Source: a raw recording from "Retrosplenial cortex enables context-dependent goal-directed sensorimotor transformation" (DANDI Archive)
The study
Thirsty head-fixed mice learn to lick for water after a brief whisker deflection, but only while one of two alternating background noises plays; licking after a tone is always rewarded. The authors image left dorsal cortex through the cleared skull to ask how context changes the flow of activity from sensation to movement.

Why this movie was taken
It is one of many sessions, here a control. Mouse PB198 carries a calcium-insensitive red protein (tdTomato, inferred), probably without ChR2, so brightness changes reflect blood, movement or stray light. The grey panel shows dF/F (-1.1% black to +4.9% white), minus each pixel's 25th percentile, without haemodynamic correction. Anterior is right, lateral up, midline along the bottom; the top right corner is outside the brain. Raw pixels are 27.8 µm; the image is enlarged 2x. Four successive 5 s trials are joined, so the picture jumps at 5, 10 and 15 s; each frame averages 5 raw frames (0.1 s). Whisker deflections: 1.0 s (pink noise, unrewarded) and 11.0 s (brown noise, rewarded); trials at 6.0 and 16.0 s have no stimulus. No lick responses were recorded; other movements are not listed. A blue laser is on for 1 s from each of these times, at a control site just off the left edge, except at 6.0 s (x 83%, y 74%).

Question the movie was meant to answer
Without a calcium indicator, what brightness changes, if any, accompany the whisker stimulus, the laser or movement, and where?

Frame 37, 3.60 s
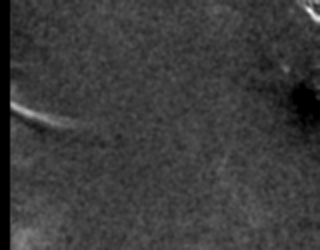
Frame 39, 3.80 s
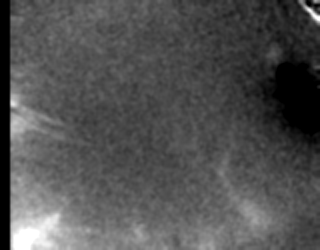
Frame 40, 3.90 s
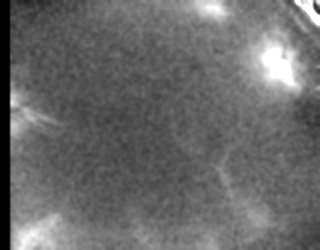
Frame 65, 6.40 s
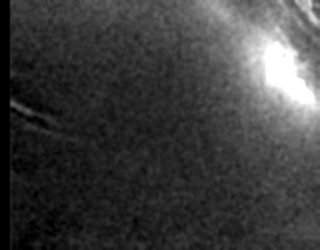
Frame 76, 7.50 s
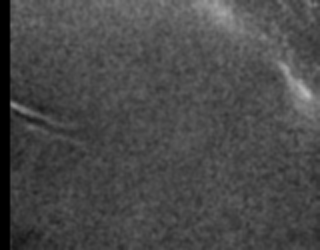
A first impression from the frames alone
A vessel-like line brightens without a dark partner during strong movements, possibly a vein being emptied. At 3.8, 3.9, 4.5 and 11.3 s a thin kinked line becomes bright together with the midline and posteromedial corner; fainter versions appear at 3.6 and 5.1 s. A simple sideways shift of a dark vessel should give a bright and a dark edge, as the posterior border does, but no dark partner is evident here. Inference: less absorbing blood in a surface vein, or a change of focus, may explain it. Pressing of brain against skull, or a pressure change during straining or jaw movement, could squeeze blood out of midline veins within a tenth of a second. Slow arteriole dilation could not. The notes ruled out blood on arteriole speed alone, so passive venous emptying is an untested fast blood explanation for the medial half of these events.

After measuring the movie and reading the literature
Midline-draining veins brighten in abrupt pulses
In a mouse whose brain glows with a protein that does not report activity, three vein-like lines near the midline brightened together, twice for only a tenth of a second, without the dark edge a sideways shift would leave; whether blood really left them is untested.

Venous emptying is not tested here: one colour, no vessel diameter, no movement record. What can be tested is the shape and timing of the brightening.

The mouse carries a red protein that does not report calcium, so a brightening vessel means blood, movement or light. The kinked line gains 0.55-0.66 % over its surroundings at 3.8, 3.9 and 11.3 s, against noise of 0.058 %. At least two other lines reaching the midline brighten with it (correlations 0.67, 0.66), an arrangement like veins draining to the sagittal sinus (inference).

A sideways shift makes a bright and a dark edge. The posterior border shows this; the line does not, its shift component being about one twentieth of the bump. Loss of focus should darken the flanks, yet they brighten slightly, and a bump fits better than a blur in 8 of 8 vein traces across six movies, one nearly tied. Pooled pulses agree. Against this, 3 of 6 separate event fits tie or slightly favour blur, and a broad blur under a raised background cannot be excluded. Stray light would need vessels a third dimmer than tissue; that would raise pixel noise 1.45-fold in simulation, and the measured ratio is 1.02.

So reduced absorption is the leading account of the lines, at about 55 %. They move on two time scales. One is a step within 0.1 s that lasts over a second. The other is the one-frame pulse: two events, frames 27 and 62, in 3 of 3 lines, against 1 of 2,304 control samples. A passive mechanical cause fits that speed better than muscle or metabolism (inference). But each pulse comes with a broad brightening of about 1 %, as a change in the brain-skull gap or focus would also give. One pulse follows laser onset by 0.1 s; the other comes with no laser or stimulus. I put emptying at about 25 % for the pulses.

Five of five other movies, with three other mice, show slower symmetric brightening and darkening of such lines, which may be blood volume or oxygenation. One-frame pulses were not found in the other three mice; one weak case recurred in this mouse.

Searched passages of the source paper do not discuss this. The nearest opened paper, PMC11931294, reports an early haemoglobin fall in sagittal draining veins at locomotion onset; PMC12119086 shows vessel-shaped brightening in GFP mice. What I did not find in print is the 0.1 s reversible form. Raw 50 Hz frames, a second wavelength and face video would decide. Users of uncorrected movies should expect vein lines near the midline.

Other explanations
1. Sideways shift alone: under 3 %. Against: symmetric profiles, dipole about one twentieth of the bump, and the border control does show dipoles. 
2. Change of focus, tilt or brain-skull gap, including motion blur inside the 0.1 s average: about 25 % for the lines, about 60 % for the pulses. For: broad brightening in the same frames, border and rim jump together. Against: flanks bright, not dark; bump fits better when pooled. A broad blur plus a raised background is not excluded. 
3. Additive stray light: under 5 %. It would need vessels about 33 % dimmer (0.63 on a pedestal of 1.27), for which a simulation with this smoothing gives a noise-variance ratio of 1.45; measured 1.02, nulls 0.96-1.04. Dimming up to about 5-10 % cannot be excluded (simulated 1.04, 1.09). Frames 79-80 have pedestals 0.92 and 0.82 but core -0.02 and 0.13. In rec_16214369 the ratio is 1.06, upper edge of its nulls. 
4. Venous oxygenation: about 15-20 % as main cause of the slow swings; implausible for 0.1 s reversals (inference). 
5. Neural calcium: excluded if the inferred tdTomato line is right. 
6. Laser or stimulus: not excluded as triggers. Frame 62 (6.1 s) is 0.1 s after laser onset and frame 114 (11.3 s) is in laser and 0.3 s after whisker deflection; but frames 27 (2.6 s) and 39-40 (3.8-3.9 s) are with the laser off and no stimulus. A direct light effect is therefore unlikely.

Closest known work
Nearest: PMC11931294 (opened in passages), Eyre et al. 2025. Same: veins from the sagittal sinus lose haemoglobin early after movement onset (mean minimum -2.77 %). Differs: locomotion, thinned window, four-wavelength reflectance, 75 µm pixels, trial averages over seconds. Left as new: abrupt, reversible 0.1 s pulses in three lines at once, 2 events in one mouse, cause untested. 
PMC12119086 (opened in passages): GFP mice; vessel-shaped brightening at locomotion onset attributed to vasoconstriction (Figure 4-figure supplement 3); also states that licking and chewing move the brain. Differs: two-photon shadow, not midline vein trees. 
PMC4181491 (opened, abstract only): dural vessels constrict about 11 % in locomotion, pial veins dilate. The vessels here could be dural or pial. 
PMC4764666 (Gao & Drew 2016): not in the open collection. Garborg 2025 preprint: seen only in a reference list.

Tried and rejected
Fixed light scaling: core follows the pedestal (r 0.62-0.89 within trials) but their ratio varies and can be near zero. Automatic traces that missed a vein or lay in glare (rec_16214363 line 2, rec_16214369 line 2) were dropped. Single-event profile fits could not separate bump from blur. Border frame-change did not rank the pulses. Earlier counting of frames 150 and 153 as clean one-frame pulses was withdrawn, as was the claim that pulses fall only at laser-off times. Displaced controls in rec_16214338 and rec_16214284 sometimes fall on glare or vessels (max 0.57-0.70), so pulse nulls there are loose. No lick-locked test: too few events.
Artefact check: a per-pixel fixed baseline (session F0, clip 25th percentile) cannot make a line appear in chosen frames; joins at 5, 10 and 15 s were excluded from pulse counts; averaging five raw frames could hide a faster vibration, which would act as the blur rival.

